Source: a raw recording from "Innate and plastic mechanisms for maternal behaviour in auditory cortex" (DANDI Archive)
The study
Virgin female mice can learn to retrieve isolated pups while co-housed with a mother and litter. The authors imaged calcium in excitatory or inhibitory neurons of the auditory cortex of female mice during pure tones, recorded pup calls and calls morphed in tempo, to ask how much call sensitivity is innate and how experience and oxytocin shape it.

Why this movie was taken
It is one of many recordings, taken to compare sound responses before and after co-housing. Mouse NV58 (C57BL/6), a naive virgin at the start, was co-housed during playback of slowed pup calls, tested for retrieval every 12 h, and imaged in vivo 24 h after first retrieving. Pure tones in half-octave steps were played; sound times are not stored. One grey two-photon panel: excitatory neurons with a calcium indicator (name not recorded) brighten as calcium rises with firing. The clip lasts 58.62 s at about 3.9 frames/s, from raw frames 328-561 of 1450. A 5-frame (1.3 s) running mean and slight smoothing blur fast events; fine flicker is photon noise. Contrast is fixed; motion and bleaching are uncorrected. Scale and orientation are unknown.

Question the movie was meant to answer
Which excitatory neurons, if any, change in brightness during the tone session, when, and how strongly?

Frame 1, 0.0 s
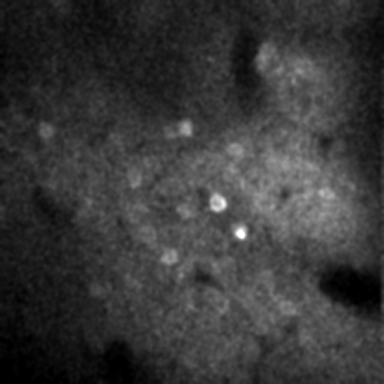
Excitatory neurons of the auditory cortex, probably in the upper layers, lie here in a felt of dendrites and axons that also carries the calcium indicator and gives the diffuse glow between cell bodies. Tone information normally arrives from the auditory thalamus and from neighbouring cortical cells. When a neuron spikes, voltage-gated channels admit calcium, the indicator brightens, and pumps and buffers then return it to baseline. In other auditory cortex recordings, a given tone drives only a sparse subset of cells, held in check by inhibitory neurons that are not labelled here. The session asks which of these cells respond to tones now that this female has begun retrieving pups.

At this moment a few somata stand out and most others barely rise above the neuropil. One of the two brightest is a ring around a dimmer centre, as expected when the indicator fills cytoplasm but is excluded from the nucleus; its smaller neighbour looks more filled. Dark, unlabelled gaps are probably blood vessels, and the uneven neuropil glow may reflect patchy expression or vessel shadowing. One frame cannot separate high calcium from strong indicator expression, so the bright cells are not yet evidence of firing, and only a change from their own baseline would be.

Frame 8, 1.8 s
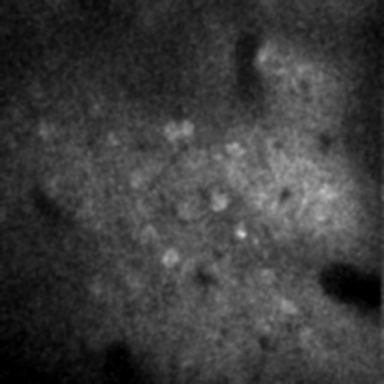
The two brightest neurons lose signal steadily over these 1.8 s, while the neuron nearest below them stays about as bright, so this is not a general loss of light. A fall over one to two seconds fits calcium being pumped out and buffered after spikes fired before the clip began, which would mean that part of their first brightness was activity rather than strong expression alone.

Movement is an unlikely cause, because the static rings, vessel edges and neuropil pattern around them stay in register. The larger cell's dark nuclear centre becomes hard to see as its cytoplasm dims toward the photon noise, so the lost ring need not mean a new depth.

In the upper pair, the fainter neuron starts to brighten only at the end, nearly matching its partner. With the plane steady this is probably the start of a calcium rise, its onset spread out by the averaging. Without sound times, neither change can be assigned to a tone.

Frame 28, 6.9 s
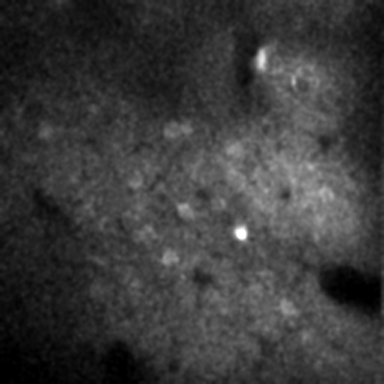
The smaller of the two cells that were fading now fires strongly. It dims a little further until 2.8 s, is clearly brighter at 3.6 s, and from 4.4 s is largely at display white, so its peak cannot be measured. It stays in place while nearby somata show no matching rise, so calcium entry is much likelier than movement. Several seconds at this level suggest a burst or repeated firing, with slow clearance. Its larger neighbour keeps fading almost into the neuropil, so the two are not acting together.

The fainter cell of the upper pair completes its own rise, peaking near 2.8 s and again near 4.9 s before decaying in place. A soma toward the opposite edge, a punctum and a short process light up together near 3.1-3.3 s, joined by long arching processes nearer the upper vessel; most fade by 5.1 s. These are probably a cell and neurites carrying brief calcium signals, although a slight softening of the static texture near 3.8 s allows a small focus change to contribute. At 6.9 s a patch beside the upper vessel and a nearby process brighten, probably another activation. None of this can be tied to a tone.

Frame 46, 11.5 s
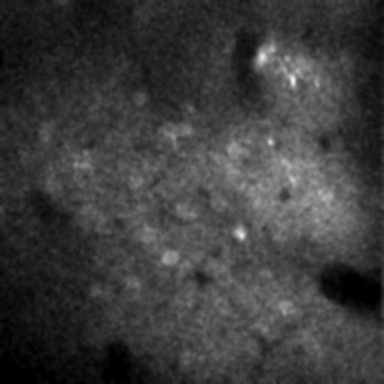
The small neuron that fired strongly is now clearing its calcium. It stays near display white until 7.7 s, then shrinks and dims in place to a faint spot by 10.8 s, as expected if spiking stopped or slowed and pumps and buffers caught up. The clipped peak prevents a decay-time estimate. A small rebrightening from 11.3 s may be the start of renewed firing.

The patch beside the upper vessel resolves into two bodies. The one against the vessel wall peaks near 8.4 s; a second lobe, farther from the wall, starts about a second later, peaks near 9 s, and both then fade. Their rise and decay in place favour calcium, and the different onsets suggest two cells or compartments.

The fainter cell of the upper pair rises again near 10 s, with a process and a punctum lit beside it. At 11.5 s, a cluster of puncta next to the vessel-side patch brightens abruptly, with scattered spots farther down. These are probably dendritic segments or axonal boutons active together. Most somata show no comparable rise, so strong activity remains sparse.

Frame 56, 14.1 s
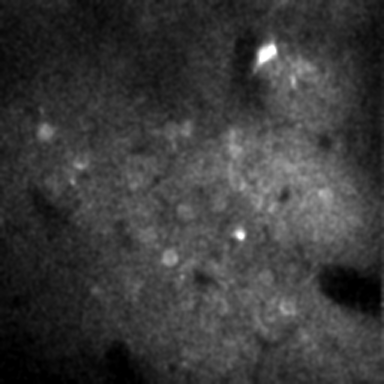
Several excitatory sources become active together, the widest overlap so far. Around 12-12.5 s the puncta near the upper vessel, two somata near the opposite edge, two fainter somata in the dim tissue between and the small neuron are all raised within about a second of each other. Shared input or a brief network event could do this, though chance overlap remains possible. The dark-centred edge soma brightens by 12.0 s, peaks near 12.5 s and is fading by 14.1 s; its neighbour rises more gradually and remains raised. The small neuron dims between 12.3 and 13.6 s, then rebrightens in place at 14.1 s.

The strongest rise is in the lobe farther from the upper vessel's wall. It brightens by 12.5 s and stays at display white from about 13 s, so its peak is unmeasured; the sustained level fits repeated firing. The wall-side body, bright near 8 s, rises little. The adjacent puncta fade while the lobe climbs, so the two signals probably reflect separate events or sources. If the puncta are boutons they could be inputs to it, but the order alone cannot show that.

The static rings and neuropil pattern do not depart from their usual form here, so a depth shift is unlikely to explain these rises.

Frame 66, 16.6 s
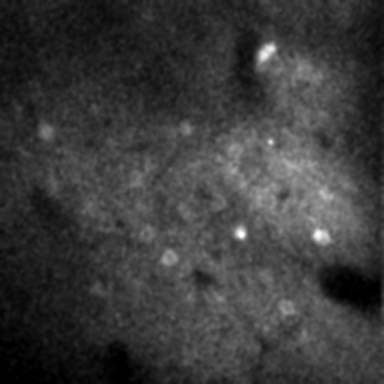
Another excitatory neuron, just above the large lower vessel, joins the active set. It is barely visible at 15.4 s, slightly brighter at 16.1 s, and bright by 16.6 s, while its neighbours show no matching rise. That abrupt, isolated gain fits calcium entry during a burst, although the averaging blurs its onset.

The small neuron's renewed activity is now clear: its signal grows to about 14.6-15.4 s, then shrinks in place by 16.6 s as calcium is cleared. The outer lobe beside the upper vessel also starts to dim after about 15.4 s, so its boundary with the weaker wall-side body shows again. Near the opposite edge, the dark-centred soma has sunk into the neuropil, and its neighbour fades more slowly.

A single punctum in the brighter neuropil, which also flashed near 12 s, appears by 15.6 s, peaks near 16.3 s and is just starting to fade at 16.6 s, so it is probably a bouton, spine or process with a brief calcium signal. The surrounding static pattern is unchanged, so these are unlikely to be structures crossing the plane. Unlike the overlap near 12 s, these onsets are staggered.

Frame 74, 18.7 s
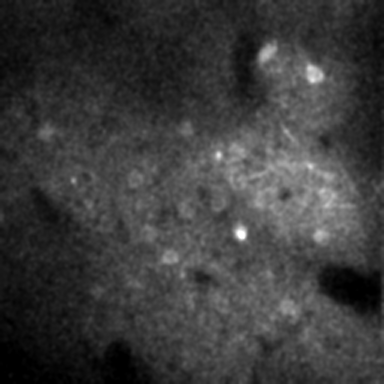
The small neuron begins a third calcium rise while a new cell joins the active set near the upper vessel. The small neuron dims in place until about 17.9 s, is bright again by 18.4 s and near display white at 18.7 s, suggesting repeated bursts separated by clearance. The new cell is barely raised at 17.9 s and bright by 18.4 s.

Fine processes, including a long arching one, and two puncta appear in the same step. One punctum rises closely in time with the new cell, so it could be its neurite or share its input. As at 3.6 s, processes light up alongside the small neuron, so they could also be its own. The static texture softens slightly between about 17.2 and 18.2 s and recovers by 18.7 s, so a brief focus change may deepen the dip before these rises, but it does not outlast them.

The neuron above the lower vessel peaks near 17.2 s, then falls smoothly, losing about half its signal by 18.3 s, as calcium clearance should. The outer lobe beside the upper vessel fades gradually in the same way. The punctum that was bright near 16.3 s is gone by 17.4 s.

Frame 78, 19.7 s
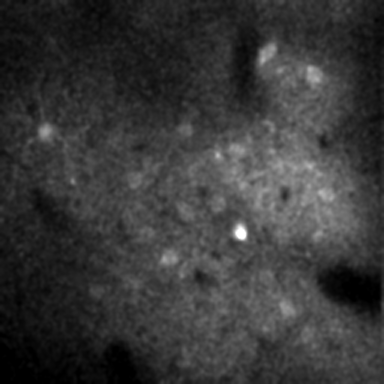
The small neuron keeps firing, or is at least still loaded with calcium: it stays saturated and its bright area grows until about 19.5 s, while most of what appeared alongside it fades. The arching and straight processes remain visible through about 19.2-19.5 s and are faint by 19.7 s. That lifetime is close to the averaging window, so one very brief event, smeared in time, could explain them; the surrounding static texture now matches the rest of the recording, so a depth excursion is the less likely cause. One punctum is dimmer but still visible at 19.7 s.

The new cell near the upper vessel peaks near 18.9 s and has lost almost half of its rise by 19.7 s, a steady decay in place that fits a short burst followed by calcium clearance.

Near the opposite edge, the soma that was active around 13 s brightens again from about 18.7 s and is still climbing at 19.7 s, with thin neurites radiating from it by 19.2-19.5 s. Spikes spreading into its proximal dendrites would produce this.

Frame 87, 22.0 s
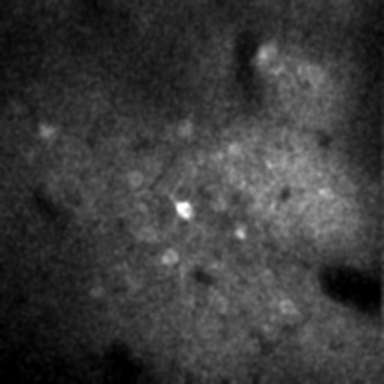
An excitatory neuron that had shown only small rises, up and across from the small neuron, now fires strongly. Its soma is already faintly visible in place at 19.7 s and stays so until 21.0 s, brightens by 21.2 s and reaches display white by 22.0 s. A neurite leading away from it lights up too, probably a proximal dendrite that calcium enters as spikes spread back from the soma. Nearby somata show no comparable rise, which favours a burst in this cell. The ramp lasts about as long as the averaging window, so the true onset could be sharper.

The small neuron's third event ends meanwhile: it shrinks in place from 20.0 s to a modest spot, as expected from calcium clearance. The cell near the upper source fades into the neuropil by 21.0 s, and the soma near the opposite edge peaks near 20 s, then dims and loses its visible neurites.

The static rings and a dark oblique line, probably a capillary that is there throughout, hold their contrast, so the plane appears steady. The faint process below the newly active soma could be another of its dendrites.

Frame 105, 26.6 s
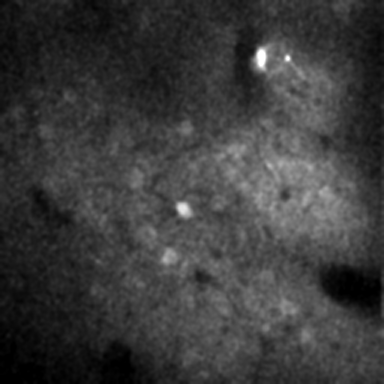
The body against the upper vessel's wall fires again, about 17 s after its own strong rise near 8 s; the brighter event at 13-16 s belonged mainly to the lobe beside it, which now stays quiet. The wall-side body is dim through 25.1 s, bright by 25.9 s and at display white by 26.6 s, compact and beside a dim ring. A punctum across the ring and a thin process brighten in the same steps, so they may be its own neurite or share its input.

The neuron that began firing near 22 s holds a high signal for about four seconds. It dips at 23.8 s and is clipped again by 25.1 s, and its neurite, which had faded, faintly relights near 25 s, which suggests a second burst. The soma is dimming by 26.6 s. The small neuron has sunk nearly into the neuropil by 24.3 s, with no sign of a fourth event.

Near the opposite edge, another soma and a short process brighten from about 23.6 s, peak near 24.3 s and fade by 25.9 s. The surrounding static pattern does not change, so this is probably a brief burst.

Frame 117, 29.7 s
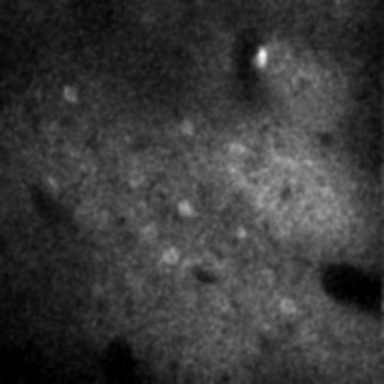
The excitatory neurons now mostly clear calcium. The body against the upper vessel stays saturated through about 28.7 s, then shrinks and dims in place to 29.7 s, so it probably stopped or slowed firing. Its neighbouring punctum and thin process fade earlier: the process is hard to follow by 28.2 s and the punctum is gone by 29.7 s. Thin neurites, with more membrane per volume, can extrude calcium faster than a thick body, which fits a shared event, but clipping hides the body's early decay and a separate origin remains possible. The neuron that began firing near 22 s pauses in its decline around 27-28.4 s, perhaps with a few more spikes, then falls toward the level of its neighbours.

At 29.7 s a soma far across the field and the small neuron, quiet since its third event, brighten together. The tissue slides sideways between about 28.2 and 29.4 s, which blurs rings and vessel edges and lets them sharpen again by 29.7 s. Both rises continue after that, so firing is the likelier cause.

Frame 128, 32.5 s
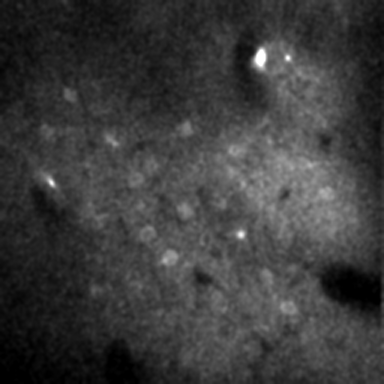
The body against the upper vessel resumes calcium entry before fully clearing. It is lowest near 30.0 s, then regrows in place from about 30.2 s to a larger saturated body by 32.5 s, consistent with renewed firing. A punctum across the dim ring from it emerges from about 30.7-31.2 s with a thin process, and keeps brightening as the process fades. This resembles their pairing near 26 s, though the punctum starts later than the body here, so a shared neurite or input is possible but not shown.

The small neuron fires again after about eight quiet seconds: it brightens sharply by 30.2 s, peaks near 31 s and eases by 32.3 s. A punctum beside it lights with it and is lost after about 31.2 s. The distant soma that rose with it peaks near 30.2 s and fades slowly.

Near the opposite edge, an elongated body beside a vessel brightens steeply from 31.7 to 32.5 s, probably a soma or thick process activating. A short process not far from it rises more slowly over 31.2-32.5 s, so the two may be linked. The static pattern is steady meanwhile, so these are unlikely to be structures crossing the plane.

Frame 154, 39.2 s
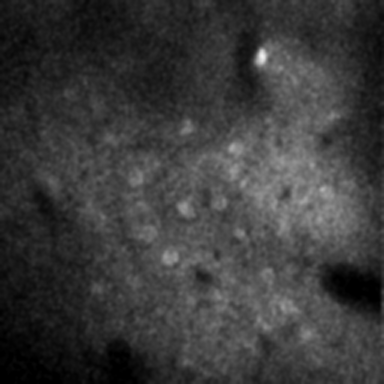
The imaged population now moves from renewed firing to clearance, and no new soma fires strongly. The body against the upper vessel is largest around 33.5 s, with a straight process running away from it at that moment, then shrinks in place and finally dims. This slow decline of over five seconds fits high calcium loading or a few continuing spikes. The small neuron rises once more to a peak near 34.6 s, then fades to a faint body by 38.1-39.2 s. The elongated body near the opposite edge drops within about two seconds, so its event was brief. Two somata in the dimmer tissue rise weakly near 36.6 and 38.1 s.

In the neuropil, a punctum and a thin straight process stand out together at 33.5 s and mostly fade by 35.8 s; the punctum lies where one flashed near 12 and 16 s. A short segment nearer the upper source peaks at 34.6 s and lingers faintly to 36.9 s. These are probably brief dendritic or axonal calcium signals.

The punctum across the dim ring vanishes by 34.8 s, returns by 36.9 s and is gone again by 39.2 s, while the vessel-side body mainly declines. Independent activity therefore fits better than a strict shared neurite.

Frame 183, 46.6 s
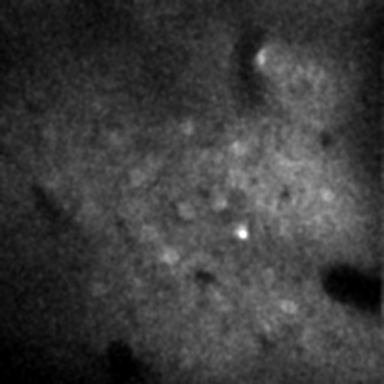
The larger neuron of the opening bright pair, quiet since its early fade, fires the strongest burst of this stretch. Its faint ring at 39.2 s becomes a saturated, filled soma by 40.4 s, with a neurite lit alongside it, probably a proximal dendrite invaded by back-propagating spikes. The neurite fades between about 41 and 42.5 s, while the soma shrinks and dims in place until it is close to its starting level at 46.6 s; once unclipped it loses half its signal in about 1.5 s. That fits one burst followed by calcium clearance, although clipping hides the peak. A stripe across the neighbouring 22 s neuron lights in the same step, either its own weak activity or a dendrite passing over it.

The body against the upper vessel had not finished: it regrows from about 39.9 s, saturates again and peaks near 42 s, a clear second bout of firing, then declines to its dimmest since it fired again near 26 s. As it clears, the small neuron brightens sharply between 45.3 and 46.6 s, firing again.

Beaded processes at 40.4 s, and others near the large lower vessel at 43.0 s, each last about one averaging window, so they are probably brief neurite activity.

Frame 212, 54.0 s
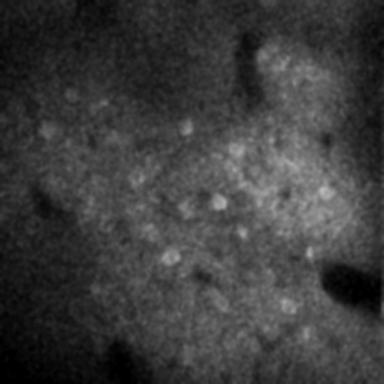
The small neuron keeps up the most sustained activity of this stretch, probably repeated firing. It dips at 47.9 s, regains strength from 49.1 s and is saturated through 50.2-51.5 s, then dims in place and is faint by 54.0 s. Renewed calcium entry followed by clearance fits best, since the static neuropil pattern shows no matching change at the dip or during the fall.

Near 49.4-49.9 s a soma toward the opposite edge, a punctum and a short process rise together, the same three that lit near 3.2 s. Their recurrence suggests one neuron with its neurites, or cells sharing an input, although a repeated brief depth change is not fully excluded. A faint soma in the dim upper tissue follows near 50.9 s.

As the small neuron clears, the soma just above it, the one that burst near 40 s, brightens between 52.7 and 54.0 s while its closest neighbour does not, which suggests new spikes. A small body at the edge of the large lower vessel appears in the same step. Across the field, one soma rises at 52.7 s and fades as another below it brightens weakly. The body beside the upper vessel sinks almost to neuropil level, so its long calcium load has nearly cleared.

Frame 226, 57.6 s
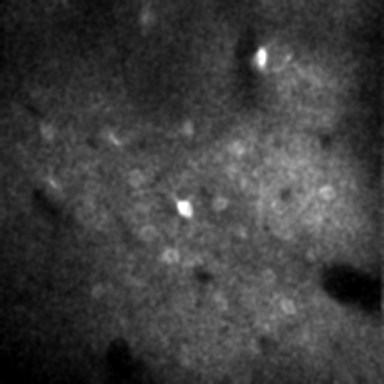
Two excitatory sources fire strongly in close succession. The body against the upper vessel, almost back at neuropil level, starts to brighten by 56.1 s and saturates by 57.1 s, fitting a new burst about 15 s after its last rise. The neuron that burst near 22 s, quiet at 54.0 s, is still faint at 56.3 s but saturated by 57.3 s, with a short neurite lit beside it, probably a proximal dendrite carrying back-propagating spikes. Each rises in place while most somata do not, so a depth shift is unlikely to explain either. Their onsets are only about half a second apart, so shared drive is possible.

The neighbour that had brightened by 54.0 s fades back to a dim ring, probably by calcium clearance. The body beside the lower vessel peaks near 54.5 s and has mostly faded by 55.6 s. In the neuropil, a punctum and a thin process brighten from 54.3 s and fade by 56.3 s; the same two lit near 33.5 s, which suggests one recurring axonal or dendritic source. Near the opposite edge, the short process and the vessel-side elongated body that rose together near 32.5 s both stand out again at 57.6 s. None of these events can be assigned to a tone.

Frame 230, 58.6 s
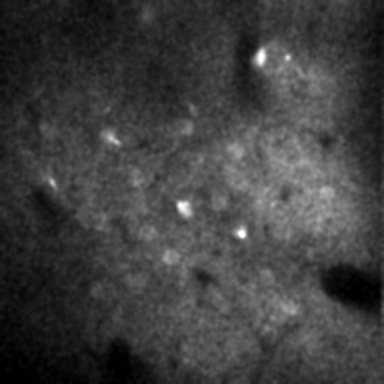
The small neuron starts another strong calcium rise as the neuron that burst near 22 s begins to clear its latest burst. The small neuron is faint at 57.6 s, climbs from 57.9 s and has a saturated core by 58.4-58.6 s. This in-place gain favours renewed firing, with the averaging stretching its onset. The other neuron loses its visible neurite by 58.4 s and its soma dims gradually, fitting a burst that has ended or slowed.

The body against the upper vessel stays bright while the punctum across the dim ring sharpens and strengthens. Their pairing has recurred, but separate activity remains possible. Near the opposite edge, the short process and the elongated body both brighten strongly, and thin processes emerge from 58.4 s. The static pattern is steady, so these are probably active rather than newly in plane.

The clip ends with several sources raised within about two seconds of each other, while most somata stay quiet. A few sources fire repeatedly, but without sound times none can be called tone-responsive.

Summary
Excitatory neurons in auditory cortex integrate thalamic and local input. Spikes admit calcium, which the indicator reports until pumps and buffers clear it. Here a few sources fire strongly while most somata stay near their starting level. Onsets are mostly staggered, but about nine of 27 followed sources overlap near 12.5 s, slightly more than chance predicts, and several rise in the last two seconds.

The small bright neuron rises from about 3.6 s, and again near 12, 14, 18.4, 30, 34, 46, 49-52 and 58 s. The larger neuron of the opening pair is the one that bursts near 40 s and rises weakly near 54 s. A third cell bursts near 22 s, again near 25 s and at 57 s.

Beside the upper vessel lie two bodies. The one against the wall is strong near 7-9, 26-29, 31-38, 40-44 and 57-58 s; the lobe next to it near 9 and 13-17 s only. The static rings and neuropil texture match almost as well 50 s apart as 1 s apart. Depth shifts are therefore unlikely to explain most changes, apart from brief softenings near 3.8 and 17.2-18.2 s; the one near 28.5 s coincides with a sideways slide.

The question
The movie answers this partly. It shows which sources changed and roughly when, but not whether tones drove them. The outer vessel-side lobe is saturated at 14.1 s and the 22 s neuron at 22.0 s. The small and 22 s neurons are dim at 39.2 s, and both are bright at 58.6 s, alongside the wall-side body. The small neuron is bright at 0.0 s and 14.1 s and weaker at 22.0 s. Other somata and processes show smaller or briefer changes.

Strength is only a lower bound, because peaks clip and the averaging blurs onsets. Without sound times, spontaneous firing is equally possible; spontaneous, correlated firing is well documented in mouse auditory cortex (PMC6968873). One recording cannot show an effect of co-housing or retrieval.

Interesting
1. The small neuron is repeatedly active at irregular intervals and looks filled, without a clear dark nucleus. In this mouse's recording from before co-housing, made during call playback, cells matching by position to the small neuron, the wall-side body and the 22 s neuron also rise repeatedly. Their activity therefore probably does not depend on co-housing or on tones. An unusually excitable cell, or an overexpressing one cut off-centre, would fit. Targeted recording and comparison of silent and tone periods would help.

2. Small groups recur together: a soma, a punctum and a process at 3.2 and 49.6 s; a punctum and a process at 33.5 and 55 s; two edge structures at 32.5 and 58.5 s. They could be parts of one neuron or cells sharing input, with moderate confidence. The wall-side body and the punctum across the dim ring are less consistent. Fast volumetric imaging with sparse labelling could trace them.

3. Neurites light up with somatic bursts near 22, 40 and 57 s and are lost before the soma clears. Back-propagating spikes with faster dendritic clearance would explain this, with moderate confidence. Fast imaging with a calcium-insensitive second label, plus somatic patch recording, would test it.

